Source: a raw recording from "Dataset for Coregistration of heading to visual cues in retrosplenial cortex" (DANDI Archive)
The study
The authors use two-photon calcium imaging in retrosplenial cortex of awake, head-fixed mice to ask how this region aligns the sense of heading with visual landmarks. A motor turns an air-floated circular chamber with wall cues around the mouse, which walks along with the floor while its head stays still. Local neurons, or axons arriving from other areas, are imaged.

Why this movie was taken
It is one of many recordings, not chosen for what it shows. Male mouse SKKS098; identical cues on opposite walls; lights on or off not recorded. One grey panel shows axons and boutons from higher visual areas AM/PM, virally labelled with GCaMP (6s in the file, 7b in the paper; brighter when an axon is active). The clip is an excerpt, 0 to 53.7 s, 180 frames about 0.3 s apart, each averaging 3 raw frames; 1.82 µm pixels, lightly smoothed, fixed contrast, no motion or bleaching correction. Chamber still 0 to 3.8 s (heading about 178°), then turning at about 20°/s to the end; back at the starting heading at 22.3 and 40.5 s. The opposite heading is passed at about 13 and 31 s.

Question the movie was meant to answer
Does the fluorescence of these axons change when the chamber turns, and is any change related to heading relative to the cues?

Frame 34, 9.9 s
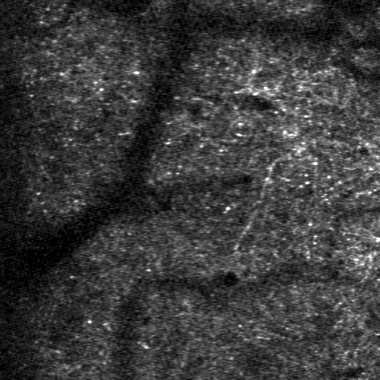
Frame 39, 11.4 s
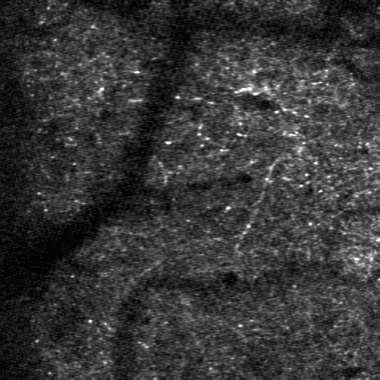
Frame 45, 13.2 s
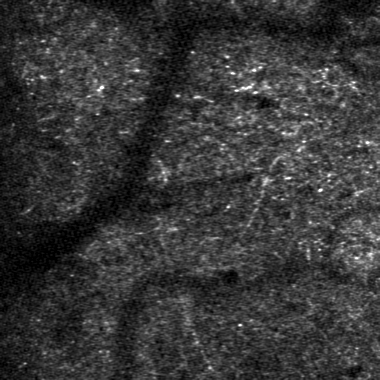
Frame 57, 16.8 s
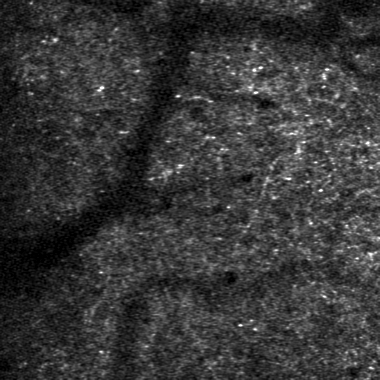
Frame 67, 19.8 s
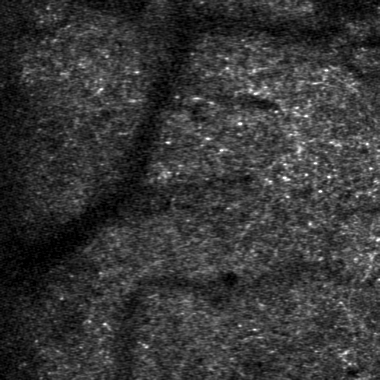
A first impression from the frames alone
AM/PM boutons light in a repeated order every half turn while the summed axon signal stays nearly flat. The pair below the upper gap peaks near 10.2, 20.1, 29.7, 38.7 and 46.2 s. The bouton near the lower end of the right-centre axon peaks near 8.4, 17.1, 26.1, 35.4, 45.0 and 53.4 s. The hook bouton peaks near 10.2, 19.2, 28.5, 38.1 and 46.5 s. Half a turn takes about 9.1 s. The order is kept rather than reversed, which argues against tissue rocking through focus. Inference: the projection carries a distributed code for orientation modulo 180°, as expected if the identical opposite walls drive it. An internal direction signal that has become twofold symmetric, or stereotyped eye movements, could do the same.

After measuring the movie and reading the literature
Visual axons repeat their sequence every half turn
In one mouse, as a chamber with matching patterns on opposite walls turns around it, many nerve endings from visual cortex light up in the same order every half turn, most likely because the view repeats every half turn; the source paper already reports such two-peaked responses.

A mouse stands with its head fixed while a patterned chamber turns around it. The movie shows endings of axons that higher visual areas AM and PM send into retrosplenial cortex. The first reader saw boutons brighten in the same order every half turn while the whole field changed little. For this movie that holds. It was not found in clips from three other mice.

I followed 600 bouton-sized spots after registration (sub-pixel motion). In 234 of them, odd half turns predict even ones with r above 0.5; about 60 would do so by chance. The sequence runs forward each time: matched order gives 0.24, reversed order at most 0.04, and all ten pairs of half turns agree. Spots in blood vessels show nothing, and removing motion changes nothing. The whole field swings by 6.5% per half turn. Tuned boutons swing by about 40%, but 25% of that is expected from noise and unrelated activity. Only one of the reader's three sets of peak times was clearly recovered.

A second recording shows the same field of the same mouse, started about 60° away. Of the 234 tuned spots, 115 match best within 15° of the same chamber heading and 35 near the 60° that time since onset would predict; chance is 58. This favours anchoring to the chamber. It is not decisive: the second clip's own repeat is marginal, half of the tuned spots do not match, and sliding that clip in time matches as well in 7% of shifts, a test that includes realigning shifts.

The repeat was absent in one other mouse's clip, undetected in a second, noise-limited in a third, and absent in a cell-body clip. Light state is unrecorded and the authors switched lights between repeats, so these clips limit how widely the result can be claimed.

The cause is inferred. The simplest is visual: the same picture crosses each receptive field twice per turn. The weak quarter-turn component suggests that boutons tell the two panel types apart. Eye movements, darkness and altered walls could not be tested. Binning and frame averaging cannot create a nine-second rhythm.

The paper designed its paired cues for this test and reports that AM/PM axons have two peaks per turn in light and lose tuning in darkness, with Fig. 4E described as showing it. Rat retrosplenial neurons are also known to take on environmental symmetry. What I add is detail from one field. The finding is real, sensibly interpreted, and already in print.

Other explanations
(1) Tissue motion or focus rocking: about 2%. Sub-pixel motion, regression changes nothing, vessels give 0.010, order not reversed. Against this dismissal: shift traces repeat weakly (0.24, 0.37).
(2) A motor, body or eye rhythm locked to time since onset rather than to the chamber: about 3%. Cross-recording agreement follows chamber heading, 115 against 35 of 234 ROIs. A mechanical irregularity of the chamber would mostly give 360°, which is weak.
(3) Stereotyped eye movements driven by the wall pattern: about 10% as a contributor. Untested (no eye trace); still cue-driven.
(4) An internal direction signal made twofold symmetric: about 3%. Not excluded by this clip; the paper says AM/PM axons lose tuning in darkness.
(5) Chance or picking of a few boutons: under 2%, given a check (p=0.003, the floor for 300 shuffles) and a check (10 of 10 pairs).
(6) Processing or excerpting: under 1%. Averaging 3 frames, 2x2 binning and light smoothing cannot create a 9.1 s period, and the clip runs continuously. Binning can mix neighbouring boutons. A single plane means depth changes are judged only indirectly. The excerpt is one of several repeats, so it cannot show whether tuning lasts.
(7) Light leak: under 1%; phases differ between boutons and vessels do not repeat.

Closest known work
PMC10082791 (opened) is the nearest: same data and same conclusion, over 7 recordings and 3 mice and with a dark control this clip lacks. What is left as new is only detail from one field: sequence order, near-flat sum, partial bouton agreement between two recordings. PMC9761682 (opened; abstract, introduction, part of methods): rat retrosplenial neurons take on the two- or fourfold symmetry of the surroundings; local neurons, freely moving, pattern persists in darkness. PMC6055052 (not opened, abstract only): model of bidirectional retrosplenial cells. PMC7064342 (not opened, abstract only): visual landmarks anchor retrosplenial neurons; not axons, not symmetric cues.

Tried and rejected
Phase_cross_correlation with an unsupported argument failed; replaced by my own registration. Motion, vessel-outline, global-signal and time-since-onset accounts tested and not supported. Order reversal rejected. A hidden 360° or 90° component was small. Larger or autocorrelation-chosen ROIs did not reveal the repeat in other mice while the same method finds it in the main movie. Modulation depth as first computed was inflated (null 25%). The whole-recording time-shift null was not informative enough to settle significance. Could not be run: darkness, changed walls, eye tracking, calcium-insensitive label.

